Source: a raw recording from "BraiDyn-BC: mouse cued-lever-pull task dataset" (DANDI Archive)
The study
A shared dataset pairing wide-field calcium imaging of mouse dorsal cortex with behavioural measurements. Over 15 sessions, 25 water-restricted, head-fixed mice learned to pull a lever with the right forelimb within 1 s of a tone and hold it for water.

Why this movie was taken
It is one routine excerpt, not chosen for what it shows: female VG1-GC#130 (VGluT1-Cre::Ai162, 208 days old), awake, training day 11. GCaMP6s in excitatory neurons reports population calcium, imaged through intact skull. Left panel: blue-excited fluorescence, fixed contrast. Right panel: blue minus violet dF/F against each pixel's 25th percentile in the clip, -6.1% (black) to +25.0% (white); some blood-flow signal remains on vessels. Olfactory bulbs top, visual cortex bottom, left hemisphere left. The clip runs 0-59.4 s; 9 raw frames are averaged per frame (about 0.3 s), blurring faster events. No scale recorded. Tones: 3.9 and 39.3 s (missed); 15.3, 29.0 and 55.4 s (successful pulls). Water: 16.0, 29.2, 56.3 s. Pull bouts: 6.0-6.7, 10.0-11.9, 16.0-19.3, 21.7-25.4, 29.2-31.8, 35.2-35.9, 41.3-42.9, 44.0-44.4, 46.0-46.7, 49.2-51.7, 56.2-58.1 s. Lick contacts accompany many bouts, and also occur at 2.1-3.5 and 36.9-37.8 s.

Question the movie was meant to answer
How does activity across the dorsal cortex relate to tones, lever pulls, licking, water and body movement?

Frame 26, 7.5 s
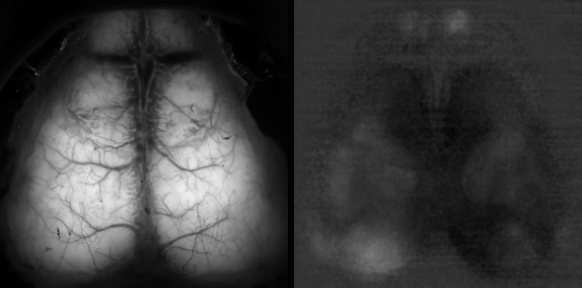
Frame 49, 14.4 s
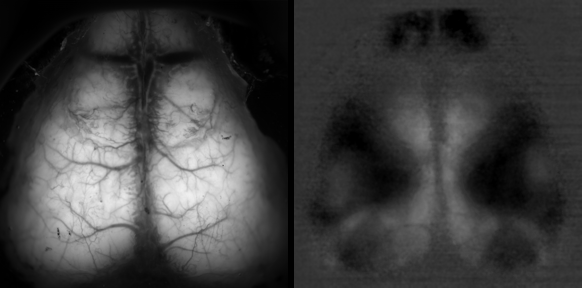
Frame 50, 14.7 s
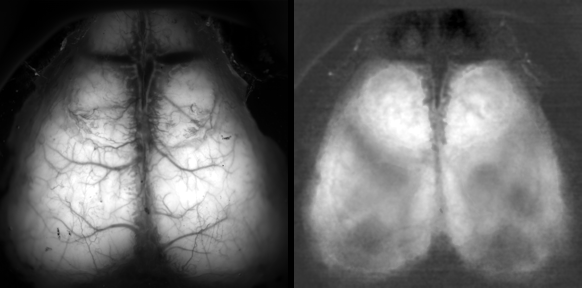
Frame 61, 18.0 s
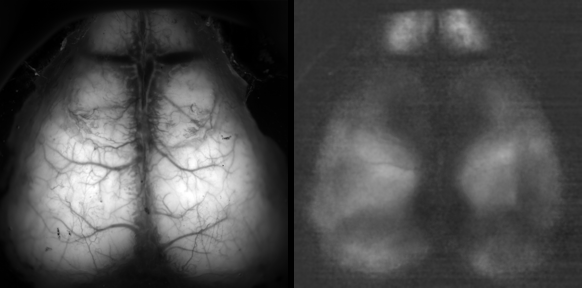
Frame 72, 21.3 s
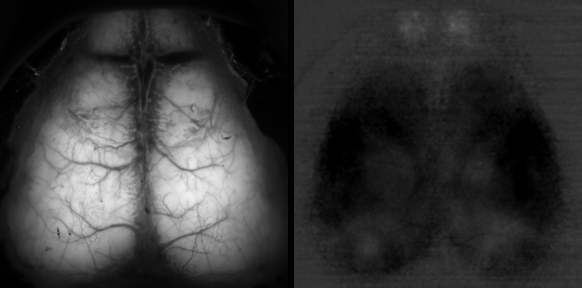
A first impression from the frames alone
The network state around a tone separates the three successful tones from the two missed ones in this clip. Seen: around the missed tones the bulbs are active (3.3 s before the 3.9 s tone; 39.0 s before the 39.3 s tone). At 39.0 s the medial limb lobes and visual patches are also raised while midline cortex is low, and 4.8 s, after the other miss, shows a similar pattern. Around the successful tones the bulbs are near or below baseline (14.4-15.0, 28.8, 54.3-55.8 s) and medial frontal and retrosplenial cortex are equal to or above the limb maps (14.4, 28.5, 55.8 s). The summary concluded that low cortical states do not separate outcomes, but it compared overall level and not which network was active. Inference: a still mouse with quiet bulbs and an active midline network may detect or act on the tone more readily than one that is moving or sniffing. There are only five tones, licking had already begun before the 15.3 s tone, and a perfect split of three and two could arise by chance.

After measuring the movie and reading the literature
Still or moving brain state before five tones
In this one-minute clip the mouse's brain looked 'still' in the second before the 3 tones it answered and 'moving' before the 2 it missed, but the pattern follows recent movement and licking, the 1 miss available in another movie came from a still state, and 5 tones cannot show that the state predicts an answer.

The test this claim needs, hit or miss from pre-tone activity with movement controlled over many trials, cannot be run here. Six movies hold 20 tones and 3 misses, and the 1 miss outside this clip goes against the claim.

What is seen: in the second before the tone, bulbs were active and limb maps exceeded midline cortex before 2 of 2 misses (bulb +4.5, +8.3%; index -7.2, -7.3). Bulbs were at or below baseline and midline exceeded limb before 3 of 3 hits (index +6.8, +3.7, +2.7). Blue-only fluorescence agrees, and the split survives 200 of 200 shifts of the regions. It is less firm in time: bulb values overlap over 3 s, and the index does not separate in the tone frame. Sliding the five tone times along the clip reproduces both splits at 8 of 166 positions.

The pattern is best read as still against moving. In 6 of 6 movies the index falls and the bulb rises with load-sensor movement, and both recover over two to three seconds after a lick or pull. The task delays tones after pulls but not after licks, and both misses followed licking that ended 0.4 and 1.5 s earlier. The 15.3 s hit was already in motion: cortex surged at 14.7 s and licking began at 14.9 s. Cause is untested.

Is the state about the tone? The evidence is mixed. Uncued pulls after a pause come from an index above the clip mean in 39 of 43 cases, but midline literally exceeds limb in only 26 of 43 (3 of 6 in this movie). The chance of an uncued pull rises weakly with the index and less than with time since the last pull. Mice do answer tones: 17 of 20, 11 within 0.3 s, against 21 of 40 tone-free moments 2.5 s after a pull, but 10 of 12 at the better-matched 3.3 s.

In rec_16130858 the missed tone came from a still, quiet-bulb state and was answered late, at 1.1 s. A hit there came while limb maps were active, and in rec_16130700 a tone was answered in 0.3 s from the moving state, with too short a pull.

Averaging and baseline choice cannot create the ranking, but excerpting 5 of 176 trials, noticed by eye, could. The source paper reports pull-locked activity and bulb and retrosplenial traces that follow the pupil; I found no hit/miss comparison. Pre-stimulus cortical state that predicts responding is published (PMC7758730). What remains as new is a bulb and midline/limb description from two misses, not separated from movement.

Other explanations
1. The still/midline state makes the mouse likelier to act, tone or not: about 30%, can coexist with the best explanation. For: without tones, P(pull within 1 s) rises from 0.33 (18 frames, index z < -0.5) to 0.75 (20 frames, z > 1.5); in this movie AUC is 0.70 for index and 0.34 for bulb (36 frames). Against: pooled AUC is 0.61 for index, below 0.64 for time since last pull, and 0.46 for bulb; frames are autocorrelated. Sampled once per gap, index z is 0.96 before a pull and 0.76 without at 2.5 s, but at 3.3 s it reverses (1.02 against 1.86; only 2 no-pull gaps), and at 2.5 s the bulb is higher, not lower, before a pull.
2. The state specifically aids detecting or answering the tone: about 10%. For: pooled hits against misses (14 against 3) give index AUC 0.83 (p = 0.09) and lower bulb before hits (AUC 0.90 in that direction, p = 0.03), but 2 of the 3 misses are the ones that prompted the finding. Against: the only independent miss (rec_16130858, 44.9 s) came from bulb z -0.8 and index z +1.3, with licking at 45.0 s and a pull at 1.1 s, a late answer; the 56.3 s hit there came from active limb maps (index -1.2, licking); and in rec_16130700 the 10.9 s tone was answered in 0.3 s, with too short a pull, from bulb z +0.8 and index z -1.3.
3. Chance: 1/10 by ranking; 8 of 166 by sliding the tones, for both measures together, before counting the choice of regions and frames.
4. Projection, averaging or excerpting. Blood-flow artefact is unlikely (<3%; blue-only agrees). The 0.3 s averaging can leak at most a rounding error, since only frames ending by the tone were used. The 25th-percentile baseline cannot alter the ranking in one clip, but it sets where zero lies, so 'below baseline' and the index sign depend on the clip. Excerpting matters most: 5 of 176 trials, picked out by eye.

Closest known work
Nearest: PMC7758730 (opened; Curr Biol 2020). Wide-field imaging in mice; cortical state in an enforced quiescent period before the stimulus differs between Choice and Miss trials, globally and most strongly in somatomotor cortex, tracks engagement rather than accuracy, and also predicts responses with no stimulus. Same: pre-stimulus dorsal-cortex state and response versus miss. Differs: it measures 3-6 Hz power with wheel movement excluded, which this movie (about 3 frames/s) cannot resolve. Left as new: only the bulb and midline/limb description, seen with 2 misses and not separated from movement.
PMC9671502 (opened; eLife 2022): self-initiated water-rewarded lever pulls with a 3 s lockout are preceded by multi-second wide-field changes that decode the pull; body movements decrease before a pull. Differs: no tone, hits or misses; bulb not discussed in the passages read.
PMC11016285 (opened; Cell Rep 2024): pupil and uninstructed movement predict optimal and disengaged states. Differs: minutes-long states from behaviour, no cortical imaging in the passages read.
PMC8324299 (abstract seen only): widespread movement-related activity across the dorsal cortex.
PMC12307678 (opened): bulb and retrosplenial traces follow pupil, in the same dataset.
Recalled work on whisker detection with pre-stimulus low-amplitude states was not returned by two searches; it is only a lead.

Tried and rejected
Display, blood-flow or motion artefact. Dependence on region placement (200 of 200 jitters keep the split). Longer windows and the tone frame (split fails in part). My own suggestion that hits are mostly coincidence with self-paced pulling: weakened, since 17 of 20 tones were answered, 11 within 0.3 s, although the closest-matched tone-free sample was similar (10 of 12). My own statement that uncued pulls come from the same state as cued ones: narrowed, since the literal midline-over-limb sign holds in 26 of 43. Recent licking as a suppressor of uncued pulls: 0.33 (9 frames) against 0.52 (27 frames) here, too few and inconsistent elsewhere. Bulb alone as predictor of uncued pulls: pooled AUC 0.46. Region boxes were placed by eye, not from the atlas. Not runnable: all sessions, face video, fine load-sensor data.

